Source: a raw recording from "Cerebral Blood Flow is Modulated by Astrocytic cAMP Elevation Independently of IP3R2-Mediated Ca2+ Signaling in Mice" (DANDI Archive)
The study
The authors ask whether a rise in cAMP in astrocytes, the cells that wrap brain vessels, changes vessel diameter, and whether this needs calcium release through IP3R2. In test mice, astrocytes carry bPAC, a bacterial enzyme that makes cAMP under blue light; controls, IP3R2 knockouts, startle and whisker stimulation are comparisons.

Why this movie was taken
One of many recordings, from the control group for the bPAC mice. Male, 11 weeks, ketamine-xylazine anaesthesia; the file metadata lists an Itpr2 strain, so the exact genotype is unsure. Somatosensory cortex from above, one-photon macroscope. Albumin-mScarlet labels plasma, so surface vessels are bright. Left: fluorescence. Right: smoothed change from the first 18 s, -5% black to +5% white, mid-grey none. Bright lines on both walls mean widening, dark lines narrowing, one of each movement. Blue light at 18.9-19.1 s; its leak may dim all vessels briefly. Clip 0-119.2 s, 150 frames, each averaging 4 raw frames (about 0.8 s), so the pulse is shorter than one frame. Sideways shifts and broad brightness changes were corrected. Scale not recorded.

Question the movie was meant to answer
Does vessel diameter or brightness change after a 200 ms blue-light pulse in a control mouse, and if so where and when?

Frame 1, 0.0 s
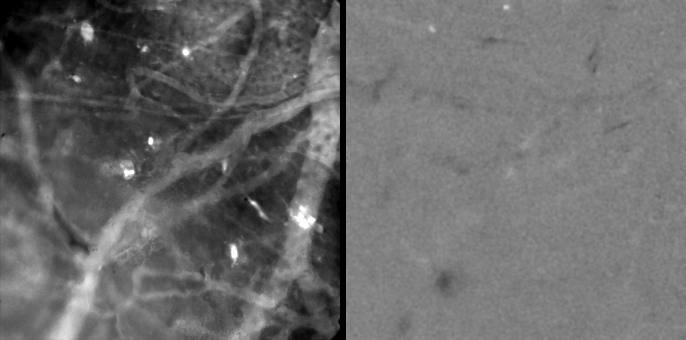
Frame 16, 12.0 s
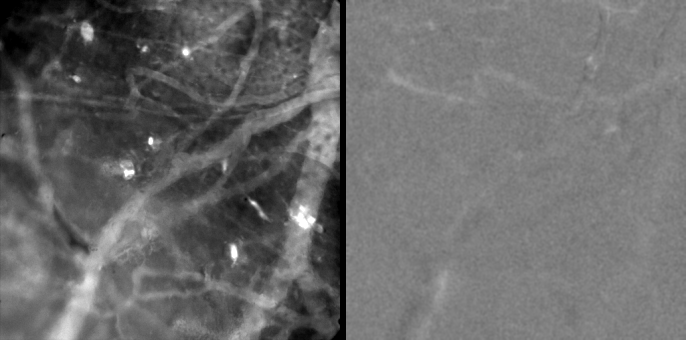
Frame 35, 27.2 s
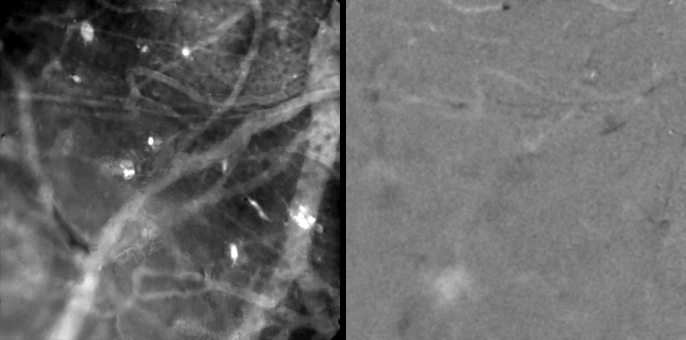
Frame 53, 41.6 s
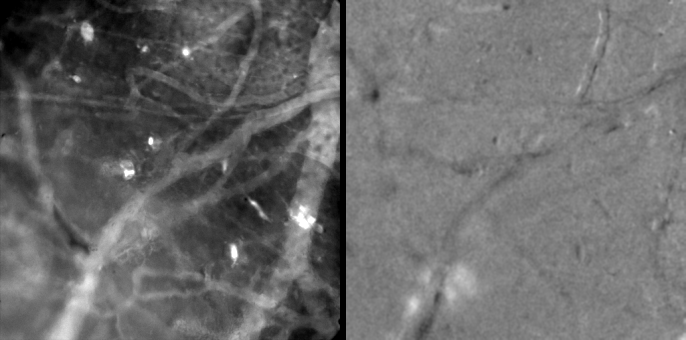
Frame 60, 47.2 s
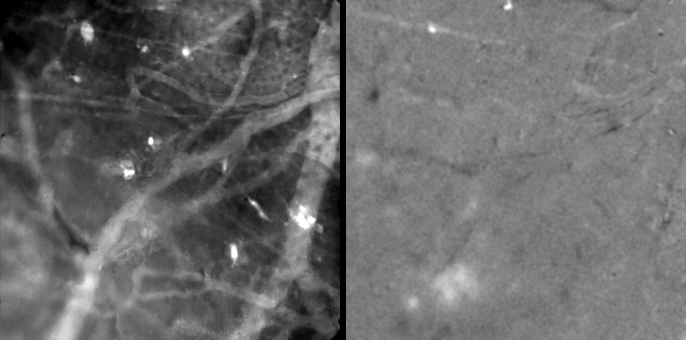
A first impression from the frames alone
One site goes from low to high to low plasma signal over about 100 s, ending as a compact dark focus linked by a thin dark line toward the new bright spot. Seen: the dark spot at 0-3 s, the first bright patch at about 17-27 s and the late dark focus lie at nearly the same place by position in the close-ups. The bright signal then splits into lobes around that centre. From about 95 s the centre darkens, well below baseline by 112-119 s, and a thin dark line runs from it along the vessel toward the bright spot that is growing at the same time. Inference: a dark focus and a bright focus along one path could be red cells packing in one segment while plasma collects in another, as when flow slows or stalls. A slow local tilt could also produce paired gain and loss.

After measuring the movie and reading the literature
A slow glow, then a dark dot
At one site on the brain surface of one anaesthetised mouse, the labelled-plasma signal rose by a few per cent over about 80 seconds, then a small dark dot formed there and a separate bright spot appeared farther along the vessel; plasma leakage and a surface optical effect both remain possible.

A leak would need depth sectioning and a red-cell channel to prove, and neither exists here. What can be said is narrower: one site in one control mouse, in one of five movies, shows a slow low-high-low change in labelled-plasma signal.

The change is real in the processed fluorescence panel. The early dark minimum, first bright patch and late dark focus fall within 3-5 pixels. Brightness goes from -1.9% to +2.4% at 81.6 s and -4.2% at the end. The early low is mostly the start of a rise seen against a baseline averaged over it. Neighbouring lobes rise at similar rates before and after the pulse; the centre's own slope did change, so a light effect is unlikely, not excluded.

The link to the bright spot is weaker than described. The centre falls after about 82 s, crossing baseline at 96.8 s; the spot emerges at 106.4 s. The spot gains far more than the focus loses. The supposed dark line is slightly above baseline and looks dark only between brightened flanks. Red cells packing at one end and plasma at the other thus lacks support, although flow cannot be measured here.

Movement is a poor account of both foci. Fitted separately they reach R2 0.53 and 0.22, but with opposite shifts; one shared shift, blur and gain gives 0.06. I first read shared jitter as flow and withdrew that.

The spot persists in recording 184 of the same field, where the dark-focus sequence does not recur. Three other fields show no patches above 1.5%, but do show weaker ones above 1.0%.

Leakage or pooling of plasma outside the lumen, perhaps with a red-cell core, is my preferred reading at about 40%. It resembles laser-made microhaemorrhages (PMC3197572), except that here the core follows the halo and the lobes later fade. A film or bubble on wet thinned skull, at about 33%, is nearly as likely. Contrast tests split: the lobes speak against pure transmission, the spot lies nearer transmission, and neither model fits fully. Landmarks in the lobes and tuft are stable, but two others shift by 0.1-0.15 pixels.

Processing could create the early low, but not obviously the compact foci; the raw file was not available. The source paper was not accessible and its record does not mention this. This is best kept as a quality warning for this recording.

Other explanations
1. Surface optics: drying or moving saline film, droplet or bubble on wet thinned skull (saline-wet thinned skull is used in the same group's sister paper; not verified for this recording). About 33%.
- For: blurred lobes, radiating streaks near 95-100 s, persistence, several sites in one field, lost fine contrast in lobes, and spot contrast nearer transmission.
- Against: capillary tuft and lobe landmarks move less than 0.06 px at the end. But the spot moves 0.12/-0.12 px and the left dark vessel -0.15/0.14 px, so small distortion is not excluded.

2. Red-cell packing and plasma collection in one vessel with slow or stalled flow (first reader). About 12%.
- For: both foci lie along one visible vessel.
- Against: lobes extend outside it, onsets differ, gains exceed losses, the line is not dark. Flow cannot be measured at 0.8 s averaging.

3. Motion, tilt or defocus. About 10%.
- For: the focus lies on a jittering wall with an apparent 0.58 px shift. Separate fits explain a fair part: dark focus R2 0.53, lobes 0.50, spot 0.22 at 114-119 s and 0.35 at 96-100 s.
- Against: the separate fits need opposite shifts (dx +0.66, dy -0.59 and dx -0.78, dy +0.55). One shared shift, blur and gain for both foci gives R2 0.06; the whole site gives 0.03-0.07, while artificial shift and blur are recovered at 0.84 and 0.93. Jitter scaled from the other walls predicts +0.65% at the focus; observed -4.27%.

4. Light-evoked response. Under 5%: the ramp precedes the pulse; the centre's slope change is the only point in favour.

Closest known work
NEAREST OPENED: PMC3197572 (passages), laser-induced cortical microhaemorrhage. Same: dark non-fluorescent red-cell core with a larger, slower plasma area (plasma half-time 17 s, red cells 0.66 s). Differs: deliberate arteriole rupture, two-photon resolution, concentric core and halo, core first. Left as new, if leakage were shown: no deliberate lesion, the core after the halo, and a second bright spot about 59 px away. None of that is established as biology.

PMC10487464 (opened at passages): same plasma label and thinned skull; vessel diameter only, awake mice for plasma imaging; source of the saline-film rival.

PMC10647121 (not opened): red-cell stalling and microhaemorrhage after oxidised red cells.

PMC9606131 (not opened): liver-secreted albumin label.

PMC5290324 (not opened): light alone dilates vessels in naive mice; timing differs here.

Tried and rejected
- Shared fast fluctuations of dark focus and lower vessel (r 0.68-0.94) first looked like continuing flow; the map shows opposite signs on the two walls, so it is vessel jitter and the argument was dropped.
- Whole-site and joint-focus shift, blur and gain models: R2 0.03-0.07 and 0.06. Separate local fits were better, up to 0.53, but with opposite shifts.
- Mass transfer from focus to spot: sums do not balance.
- Fine-contrast test, repeated with matched shapes: against pure transmission in the lobes, nearer transmission at the spot, fully fitted by neither. Undecided.
- Diffusion fitting not attempted: unknown scale, 12 s of growth.
- Movie 16130003 not opened: no plasma label.

COULD PROCESSING MAKE IT? Broad brightness division and the averaged baseline can create the early 'low' and tilt slow trends, but not compact foci that appear in the fluorescence panel. Sideways registration and 4-frame averaging can alter wall signals and hide fast motion; a shared shift does not reproduce the foci. The 119 s excerpt hides what preceded and followed. The unprocessed raw file was not available.

